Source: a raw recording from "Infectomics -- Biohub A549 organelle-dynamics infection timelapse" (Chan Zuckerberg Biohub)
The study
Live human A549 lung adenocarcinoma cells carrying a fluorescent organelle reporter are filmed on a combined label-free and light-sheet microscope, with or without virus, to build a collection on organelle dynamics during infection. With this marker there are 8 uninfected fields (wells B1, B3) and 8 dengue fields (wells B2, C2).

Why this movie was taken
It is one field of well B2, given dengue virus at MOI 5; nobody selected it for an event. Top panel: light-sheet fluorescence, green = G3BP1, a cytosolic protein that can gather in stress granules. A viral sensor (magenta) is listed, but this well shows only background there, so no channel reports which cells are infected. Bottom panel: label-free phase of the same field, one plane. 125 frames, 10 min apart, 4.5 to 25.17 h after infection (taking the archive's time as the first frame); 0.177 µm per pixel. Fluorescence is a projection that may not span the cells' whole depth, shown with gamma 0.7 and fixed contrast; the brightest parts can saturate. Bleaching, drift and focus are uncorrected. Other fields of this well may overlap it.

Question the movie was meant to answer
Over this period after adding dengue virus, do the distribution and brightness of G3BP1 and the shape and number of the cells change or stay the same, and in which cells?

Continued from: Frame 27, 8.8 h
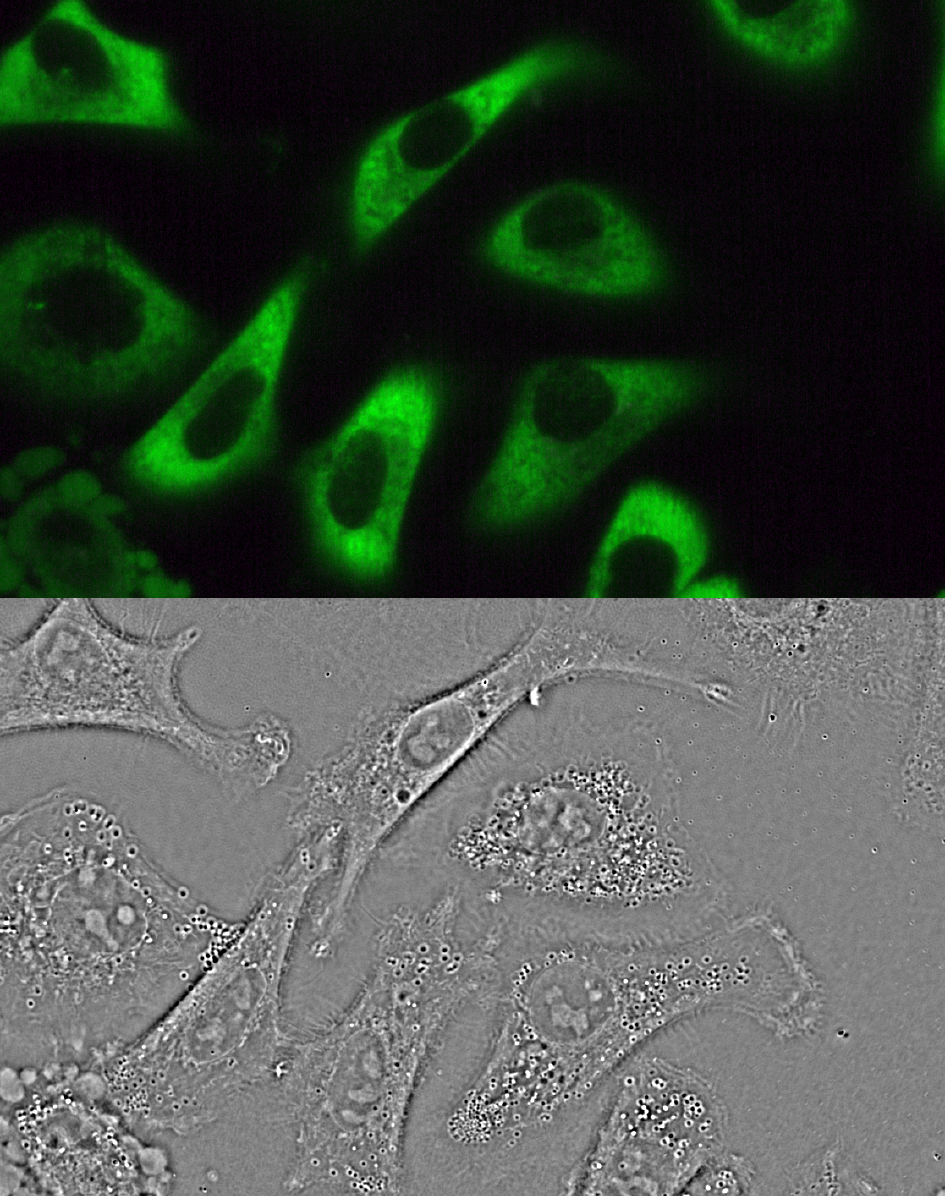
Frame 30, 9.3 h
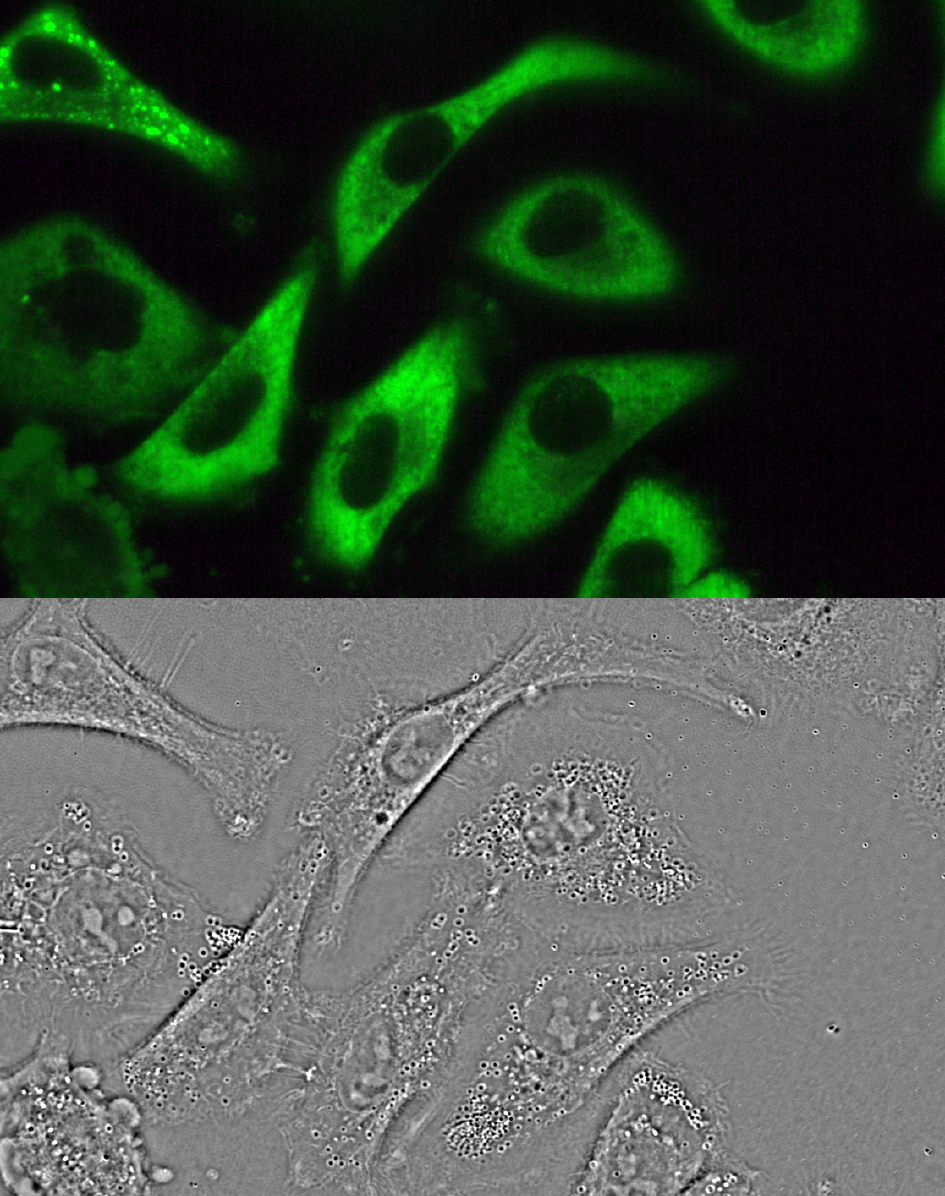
The upper-left cell is now assembling stress granules, the first clear G3BP1 condensation in this field. Its cytosol is nearly uniform at 8.8 h, tiny puncta appear at 9.0 h, and by 9.3 h many bright, larger foci lie around the nucleus and along its process while the cytosol between them dims. This suggests recruitment of existing G3BP1, with foci growing or fusing, as expected when stalled translation releases mRNA. PKR sensing dengue RNA and phosphorylating eIF2α is plausible, but infection is unmarked and another stress could do this. Neighbours under the same light stay diffuse, arguing against a uniform field-wide trigger. The cell keeps an intact nucleus and ruffled tip, so it is not visibly dying.

The lower older sister loses its broad lamella by 9.0 h, leaving a tapered end with retraction fibres; its directed migration was brief. In the leftmost cell, the G3BP1-poor pockets that have lain beside the nucleus from the first hour persist, with a few puncta along their edge but no new granules. Phase shows no matching round vacuole, so a region crowded with organelles is as likely as a vacuole.

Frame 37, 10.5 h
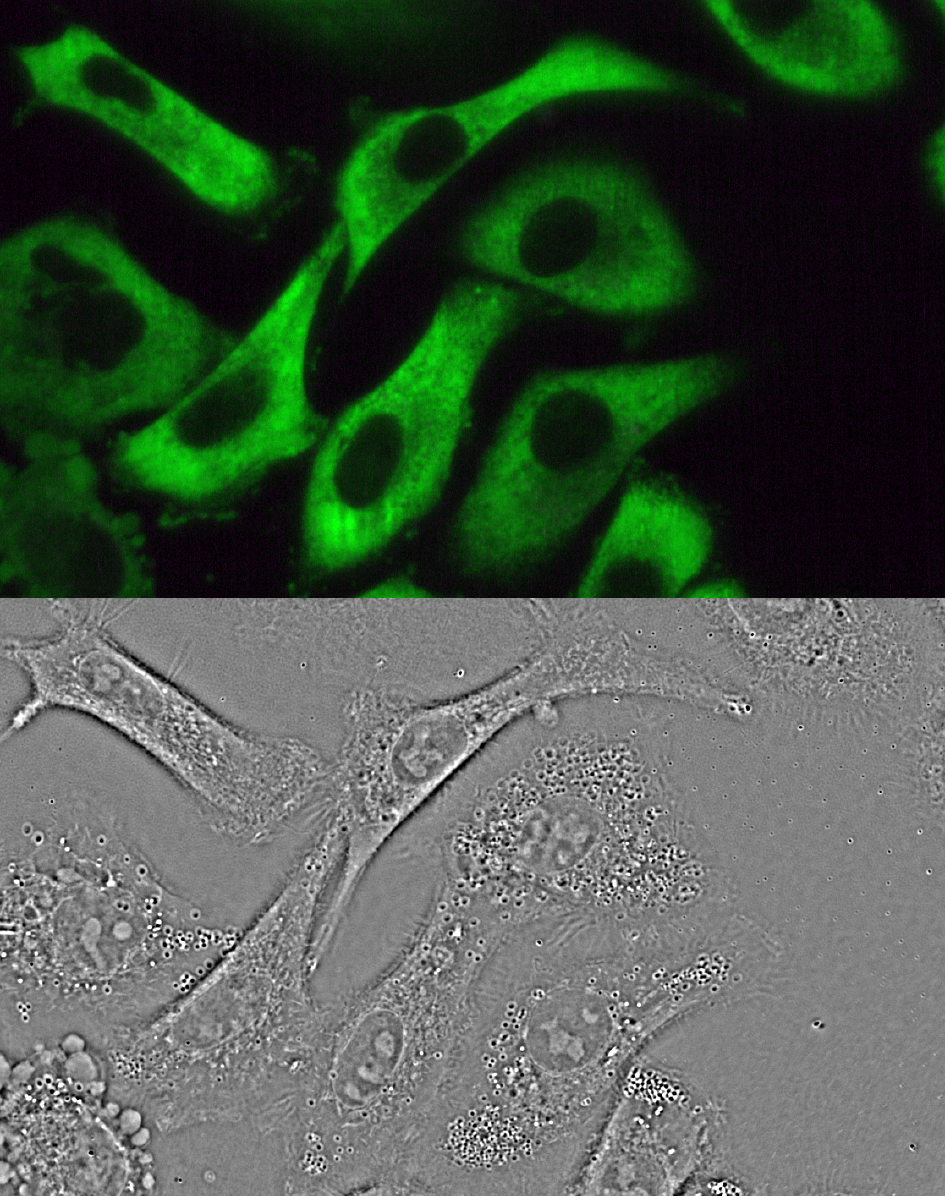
The upper-left cell dissolves its stress granules, so its arrest was a reversible episode lasting about an hour. Bright foci are still abundant at 9.8 h; by 10.2 h only a few remain beside the nucleus, and by 10.5 h G3BP1 again fills the cytosol smoothly. The return of cytosolic signal favours G3BP1 release over its degradation, and the loss holds across focus changes. Translation has probably restarted, for example through GADD34–PP1 dephosphorylating eIF2α. In hepatitis C-infected, interferon-treated cells, granules cycle this way [PMC4996823], but viral suppression or a passing non-viral stress would also fit. The cell remains motile, drawing its rear into taut processes while its ruffled front reaches the spindle-shaped cell.

The younger sisters' refractile junction is no longer evident, so abscission has probably finished; the right sister extends toward the upper older sister. The leftmost cell's puncta fade as the G3BP1-poor pockets around its nucleus widen. The corner cell keeps remaking its blebs from frame to frame, so its actomyosin cortex is still working.

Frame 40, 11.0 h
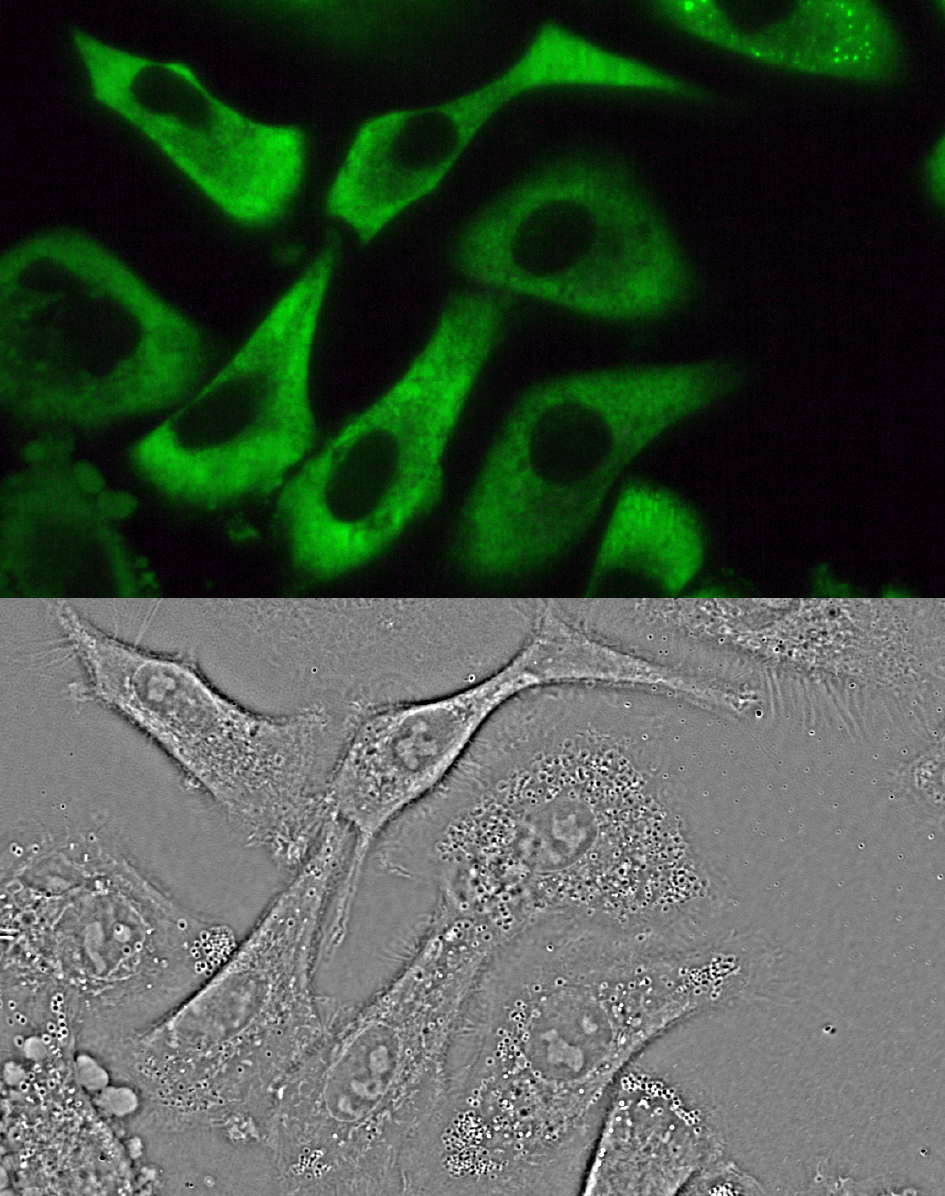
A second cell, at the upper right edge of the field, is now assembling stress granules. Its G3BP1 is smooth at 10.5–10.7 h, fine puncta appear at 10.8 h, and by 11.0 h bright foci of varied size dot a dimmer cytosol, so existing G3BP1 is probably condensing onto mRNA released by stalled translation. This onset takes about 20 min, much as in the upper-left cell, which stays diffuse after its own episode. Responses at different times in separate cells fit cell-by-cell triggering, such as PKR sensing viral RNA once replication crosses a threshold, but infection remains unmarked. The responding cell also withdraws its margin, leaving a fringe of retraction fibres; whether stress drives this is unclear.

The upper-left cell pulls its rear forward, while the spindle-shaped cell draws its lower cytoplasm toward the nucleus, leaving a thin tail, probably through actomyosin contraction. Their G3BP1 stays diffuse. The corner cell goes on remaking its blebs.

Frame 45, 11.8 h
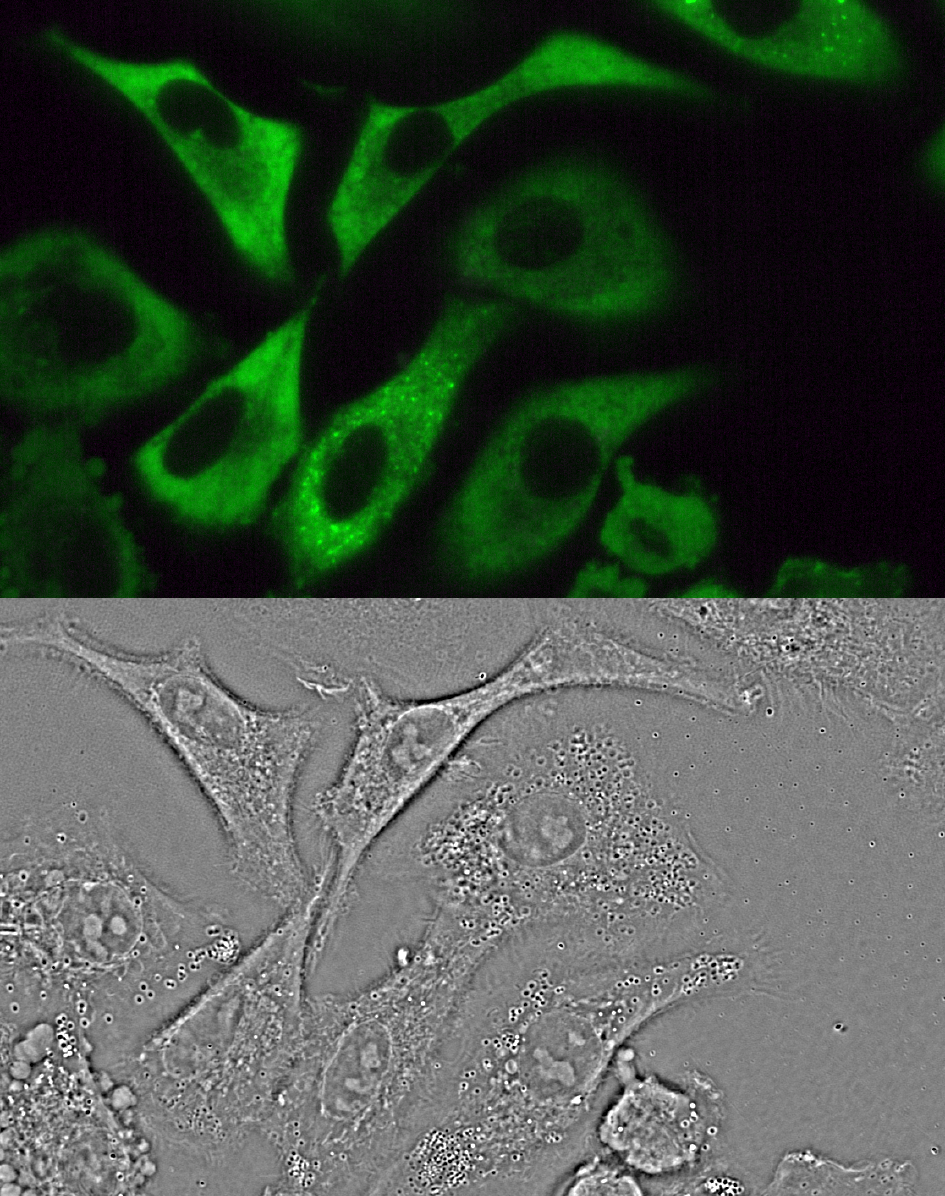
The right younger sister is now assembling stress granules, the third cell to do so. Its G3BP1 is still largely smooth at 11.5 h, becomes grainy around the nucleus at 11.7 h, and by 11.8 h forms many small bright foci, probably as mRNA leaving stalled ribosomes is crosslinked. Its left sister, from the same division about five hours earlier, stays diffuse, so shared lineage and exposure do not synchronise the response. Unequal viral RNA load or PKR signalling could explain that, but infection remains unmarked. The upper-right cell meanwhile loses many foci as its cytosol refills, suggesting its episode is also reversing, although part of the cell lies outside the field.

The cell at the lower edge rounds up onto retraction fibres by 11.2–11.3 h. By 11.8 h it blebs beside a second rounded body, with G3BP1 excluded from a compact central region, so this is probably mitotic exit with polar blebbing rather than apoptosis. G3BP1 stays diffuse there. Division thus continues while neighbours respond to stress.

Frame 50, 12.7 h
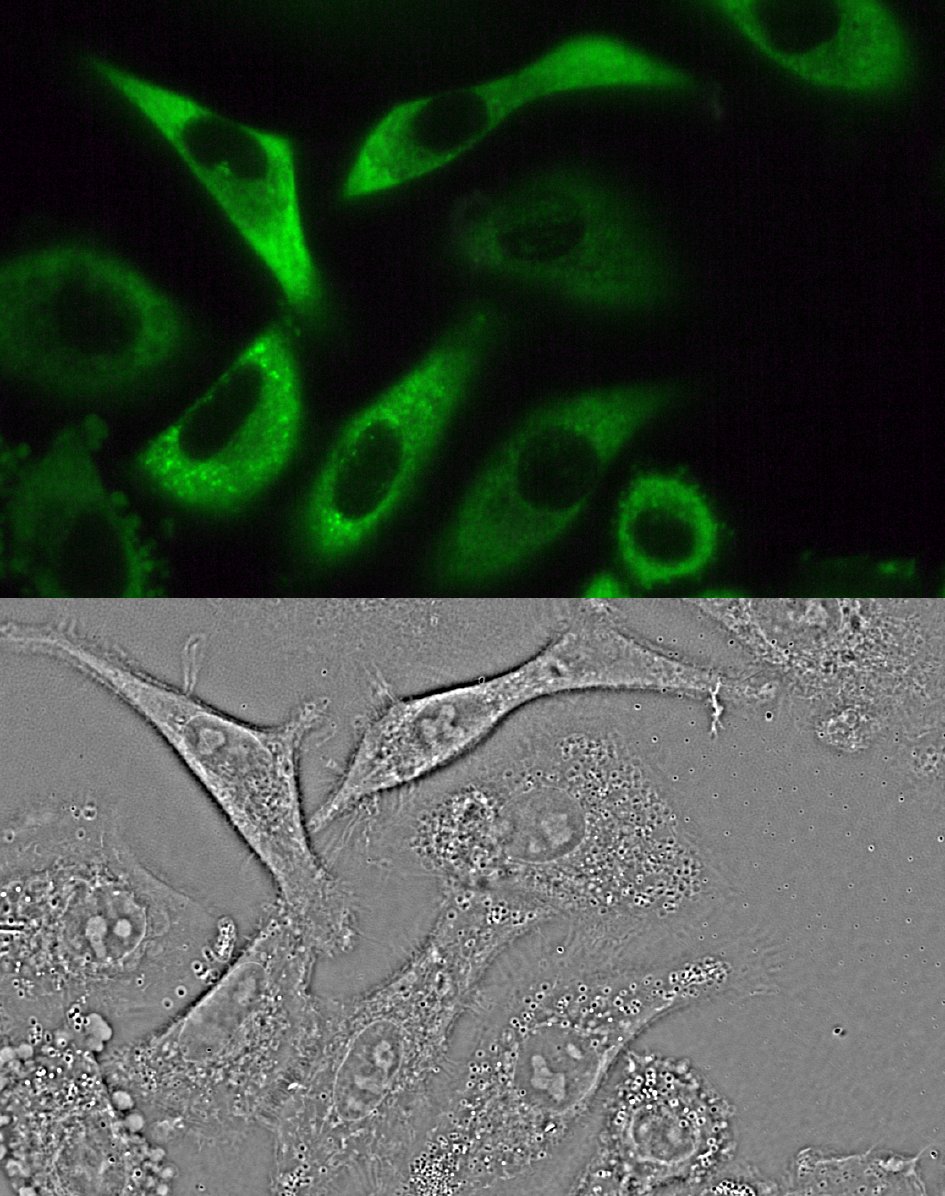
The left younger sister now assembles stress granules, the fourth cell to do so. Its cytosol is smooth through 12.3 h, turns faintly grainy by 12.5 h and holds many bright G3BP1 foci by 12.7 h. It follows its sister by about 50 min, so my earlier contrast between them reflected a delay, not resistance. Similar inherited stress or viral RNA loads crossing a PKR threshold at slightly different times is plausible, but chance would also fit.

The right sister's granules coarsen by 12.0–12.2 h, then become fewer and dimmer by 12.7 h, suggesting dissolution has begun, though a focus change may exaggerate it. The upper-right cell's visible part is smooth again, so its episode has reversed.

The spindle-shaped cell snaps in its tail between 12.0 and 12.2 h, probably by adhesion release, then tapers toward the upper-left cell. At the lower edge, the rounded post-mitotic cell regains a round, G3BP1-excluding nucleus, supporting mitotic exit, yet remains blebbed and has not spread.

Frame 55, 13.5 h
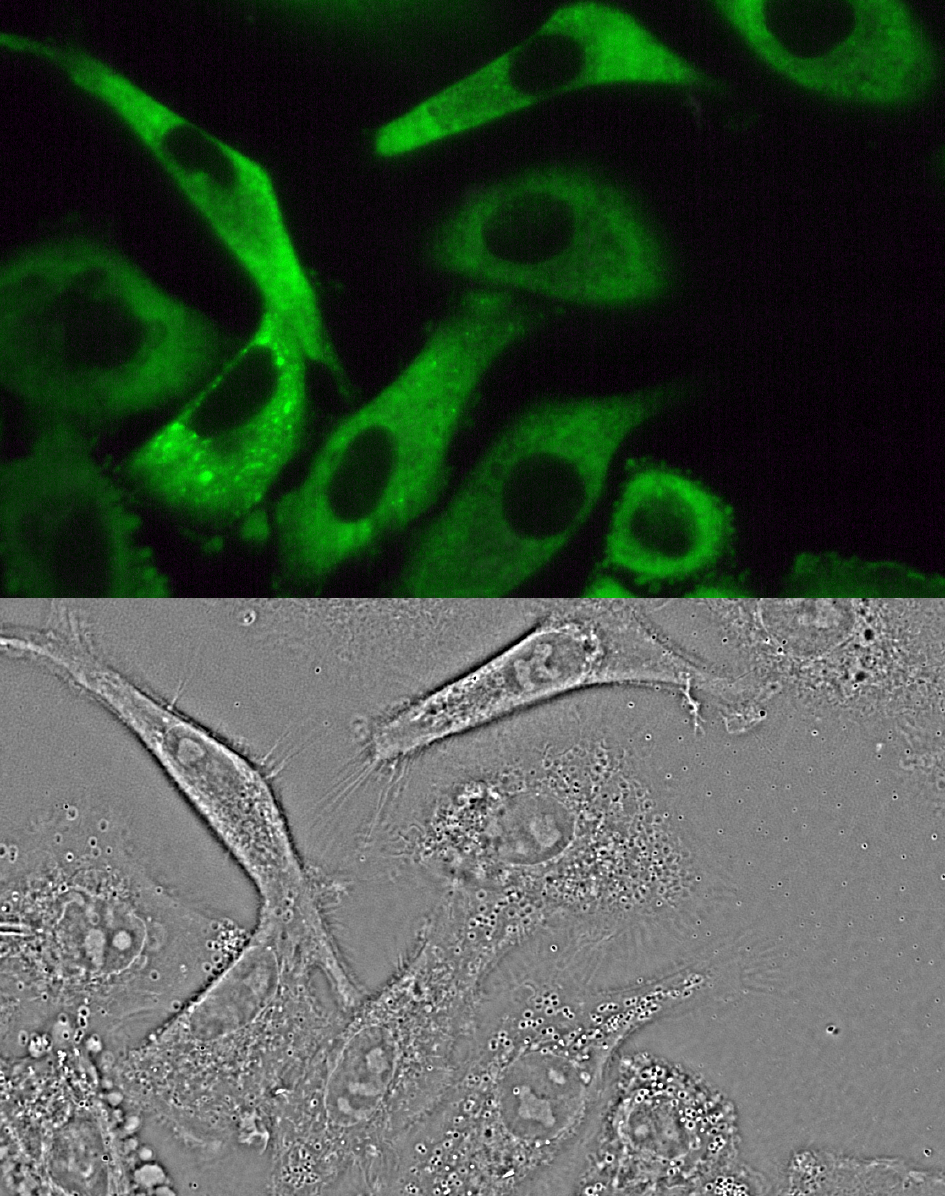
The two younger sisters are now in opposite phases of the stress response. In the right sister, the remaining bright G3BP1 foci are mostly gone by 12.8 h and its cytosol stays nearly smooth through focus changes, leaving only a few fine puncta. This confirms that its granules dissolved, about an hour after they appeared, probably as translation restarted. The left sister keeps its granules: from 12.8 h they become larger and more uneven in size, crowding beside the nucleus, as expected when condensates fuse or grow. Its nucleus remains intact and its edges still ruffle, so stress has not visibly led to death. PKR sensing of dengue RNA remains plausible but unproven.

The upper-left cell stays diffuse, with no second episode, while it stretches a thin process past the left sister to the right one. Between 13.3 and 13.5 h the spindle-shaped cell retracts its tip from the upper-left cell's flank, leaving retraction fibres and a blunt end; released adhesion under actomyosin tension would explain the speed. The post-mitotic cell remains rounded and blebbed, so its spreading is delayed.

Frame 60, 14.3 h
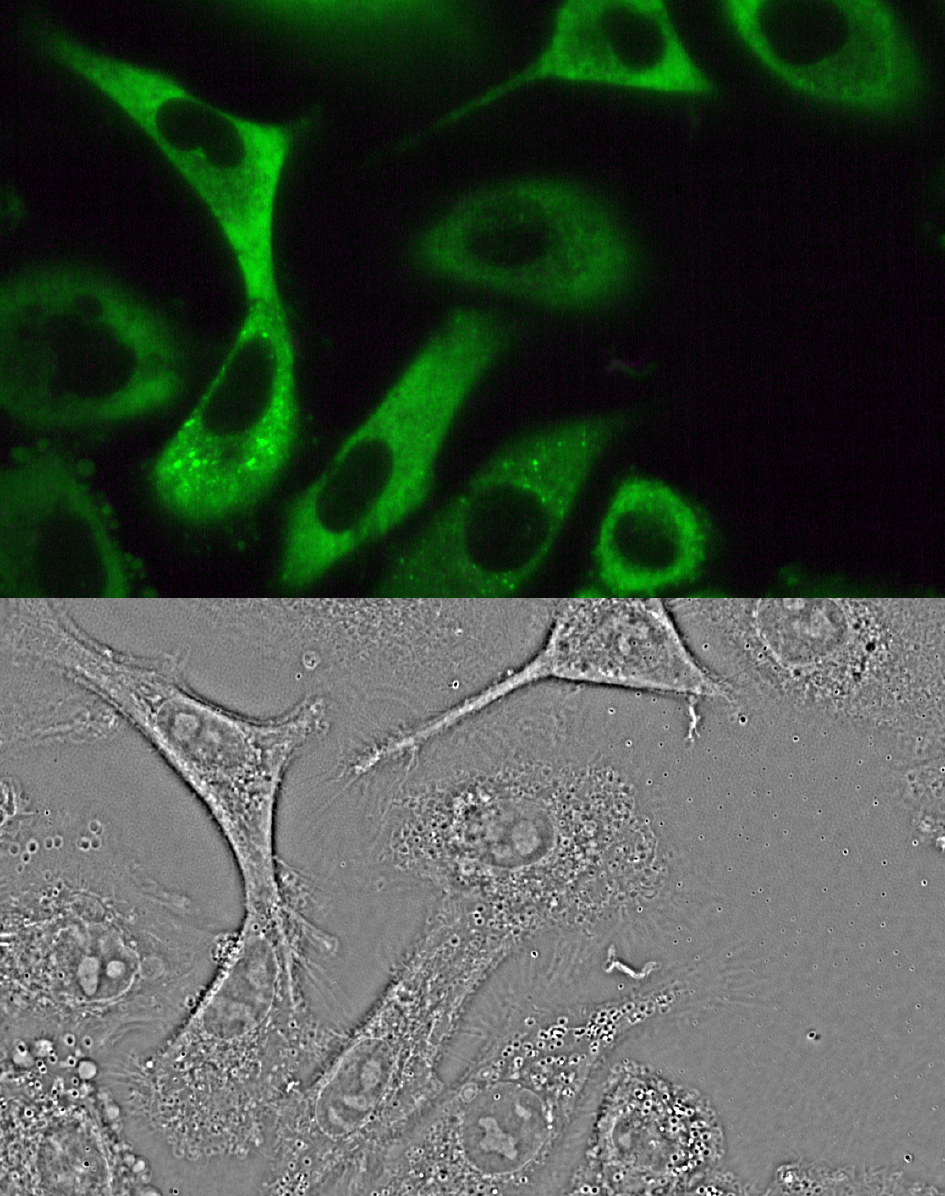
The lower older sister is now assembling stress granules, the fifth cell to do so. Its G3BP1 is smooth through 14.2 h, but within one 10-min interval scattered bright foci appear around the nucleus and into its refractile granule-filled process. This fast onset matches the earlier episodes and suggests mRNA released by stalled translation, perhaps through PKR–eIF2α, though infection remains unmarked. Its upper sister shows no clear cytoplasmic foci.

The left younger sister still holds abundant granules almost two hours after onset, against about an hour in its now-diffuse sister. Episode length therefore varies even between sisters, perhaps because eIF2α stays phosphorylated longer here.

The upper-left cell, still diffuse, withdraws its process from the right sister by 14.2–14.3 h while holding a ruffled side protrusion formed at 13.8 h, so it is redirecting its spreading. The spindle-shaped cell pulls its body away from its blunt end, drawing that end into a long tail still attached at its tip. The post-mitotic cell remains unspread.

